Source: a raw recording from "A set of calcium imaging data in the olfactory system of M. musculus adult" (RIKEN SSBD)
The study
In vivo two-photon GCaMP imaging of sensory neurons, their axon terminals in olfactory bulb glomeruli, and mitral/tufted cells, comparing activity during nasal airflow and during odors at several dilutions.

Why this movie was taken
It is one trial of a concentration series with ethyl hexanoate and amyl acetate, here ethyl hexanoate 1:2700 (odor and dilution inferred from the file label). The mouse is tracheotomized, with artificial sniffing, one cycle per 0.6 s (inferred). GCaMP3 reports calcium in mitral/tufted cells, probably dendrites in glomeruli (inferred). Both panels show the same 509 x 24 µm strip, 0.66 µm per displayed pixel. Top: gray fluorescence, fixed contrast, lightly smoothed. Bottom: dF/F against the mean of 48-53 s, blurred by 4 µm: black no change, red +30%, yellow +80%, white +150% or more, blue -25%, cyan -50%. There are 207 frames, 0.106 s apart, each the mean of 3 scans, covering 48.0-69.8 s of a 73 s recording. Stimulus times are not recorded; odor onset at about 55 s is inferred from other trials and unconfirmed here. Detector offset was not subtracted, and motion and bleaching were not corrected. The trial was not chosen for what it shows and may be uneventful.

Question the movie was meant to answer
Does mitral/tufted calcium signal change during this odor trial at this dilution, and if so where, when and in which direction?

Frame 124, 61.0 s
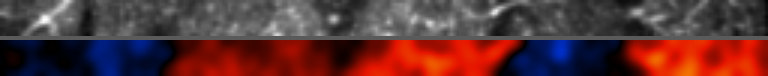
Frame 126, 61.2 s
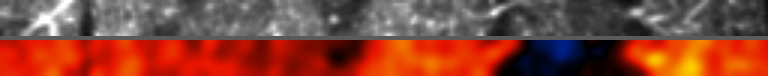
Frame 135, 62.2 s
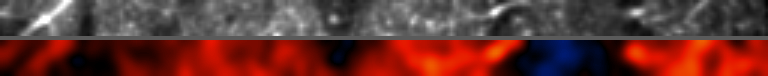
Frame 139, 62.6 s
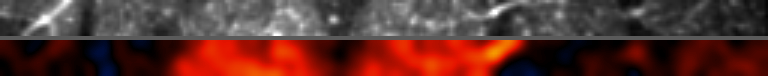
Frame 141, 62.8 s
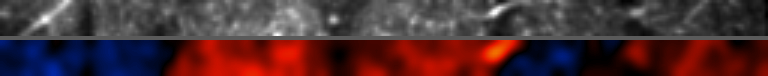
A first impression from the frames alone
Probable odor offset sets off a sequence of domain bursts instead of simple decay. Seen: the far end surges at 61.0 s. Both sides of the dark gap flip from below baseline to 30-34% at 61.2 s. Neuropil before the bright spot peaks at 61.8-61.9 and again at 62.5-62.6 s, while the curved process stands out most at about 62.6 s. The gap domains had fallen at odor onset, while the far end had been excited, so a rebound from suppression cannot be the only rule. From the notes, the gap-side burst recurs in all five trials near this time, but stimulus times are unrecorded. Inference: glomerulus-specific offset latencies, or a flow transient at valve closing that drives mechanosensitive inputs in turn.

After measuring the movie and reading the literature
Bursts at probable odor end, mostly sniff-paced
When an odor probably stops, some patches of one mouse's olfactory bulb briefly light up for about two sniffs, but most of the apparent order between patches is the normal sniff rhythm, and whether odor loss or a puff of air causes the burst was not tested.

What would settle the cause is missing: no blank-air trial, no valve or flow record, one odor duration, one mouse. What follows is what is seen.

About six seconds after odor onset, mitral/tufted signal jumps in parts of the strip. In the ethyl hexanoate 1:2700 trial the far end goes from about +40% to +142%, and the two domains beside the dark gap from near or below baseline to +67 and +82%. Steps of this size occur nowhere else in the control periods. Frames are unique, movement is under half a pixel, and the bright spot stays flat in five of five trials. Each frame averages three scans, 0.106 s apart; averaging and the smoothing could not create the bursts, but lags near 0.1 s are at the sampling limit, and smoothing leaks signal into the gap.

The gap-side burst recurs in five of five trials. The far-end burst occurs in three of three ethyl hexanoate and none of two amyl acetate trials, where that region undershoots and returns at about 63 s. Amyl acetate-driven domains begin to fall at 60.8-61.1 s, so odor off near 61 s is well supported though unrecorded.

The claimed sequence mostly dissolves. The far end already leads by about 0.10 s at rest, and by 0.09-0.18 s at offset. The paired peaks before the bright spot and in the curved process are successive 0.60 s sniffs. The curved process ramps through the odor and is last in one of three trials. A one-sniff delay of the domain before the bright spot is clear in two of three ethyl hexanoate trials, and its step here is no larger than steps elsewhere.

The reader's argument against rebound is weakened, since the far end dips by 11-12% at first, though in one trial this is under two SD. Early dip tracks burst size across space (about -0.7), but over few independent domains with shared baseline, and one suppressed domain shows no real overshoot.

I favour glomerulus-specific odor-offset responses (60%). A valve flow transient remains possible for the gap domains (30%): they fall at onset and rise at offset for both odors, and their sniff-locked timing fits either cause. Odor-dependent size and far-end behaviour favour odor, though adaptation could hide a transient in amyl acetate. Mechanism (rebound, disinhibition, falling concentration) is untested.

The nearest paper opened, PMC6768483, reports glomeruli responding at odor removal and, in clean air, to pressure change. PMC3578271 and PMC6397952 report OFF responses in juxtaglomerular cells and decrement-selective mitral/tufted firing. The source paper was not found. This is a new case of a known kind.

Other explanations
1. Flow or pressure transient at valve switching: about 30% for L/R, about 10% for the far end. For: L has the largest resting sniff signal (12-15%); L/R fall at onset and rise at offset in 5 of 5 trials, both odors, all dilutions; PMC6768483 shows opposite glomerular responses to vacuum on and off in clean air. Against: L step differs by odor (46-50 vs 25-29); burst lasts about two sniffs in ethyl hexanoate; far end is odor-dependent. Weakness of that: in amyl acetate the far end is adapted, which could mask a transient. Not excluded.
2. Falling concentration passing an excitatory window (a mechanism within the main reading, about 30%). For: late-odor excitation smaller at 1:100 than 1:2700 (far 5/18/38%, mid 11/16/27%, post 21/42/49%). Against: no clear delay at 1:100; confounded with trial order; far burst is larger, not smaller, at 1:2700 (steps 54/69/82).
3. Rebound or disinhibition: spatial correlation for; x 530-615 against its being sufficient.
4. Motion, gain, splice: below 2%. 5. Spontaneous event: below 2%, same time in 5 of 5.

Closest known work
Nearest: PMC6768483 (opened, passages). Mouse sensory-terminal imaging: at 0.1% odor 50.6% of lateral-bulb glomeruli responded more at odor removal than at onset, 9.6% at 1%; clean-air controls gave pressure-driven responses. Same: glomerulus-specific post-odor activity, and the flow ambiguity. Differs: sensory terminals, not seen in dorsal bulb, vacuum delivery.
PMC3578271 (opened, passages): juxtaglomerular OFF responses tracking odor duration; 2% of glomerular regions OFF. Differs: other cells.
PMC6397952 (opened, passages): mitral/tufted spikes selective for concentration decrements between sniffs. Differs: electrophysiology, awake.
PMC8127944 (opened, passages): cites rebound in tufted cells after inhibition.
PMC3610170 (opened, passages): apparent offset responses from sniff bursts in awake mice; here the fitted period stays near 0.60 s before and after.
PMC11908152 (opened, passages): non-monotonic concentration responses.
PMC8059884 (opened, passages): mitral/tufted suppression mirrors glutamate input.
Left as new: only the example itself, mitral/tufted dendritic OFF bursts under fixed artificial sniffing, with a small one-sniff delay in one domain in 2 of 3 trials.

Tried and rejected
Motion, duplicate frames, saturation, gain. 'Sequence of bursts' taken literally: double peaks are sniff cycles and far-before-gap is mostly resting phase lag. Curved process as last: 67>69>58 at 1:900, 52>78>64 at 1:100, so not repeated. Far end as never suppressed: it dips first, weakly. Dark gap as background control: carries neighbouring signal. Sniff-rate change: period near 0.60 s before and after. Sniff-phase locking as evidence for odor over flow: dropped as non-discriminating. Half-rise times for ramping domains (post, curved) unreliable, and mid at 1:900 gave a half-rise level with L (61.34 vs 61.40), against a delay. A check failed on the last movie and was redone in a check.

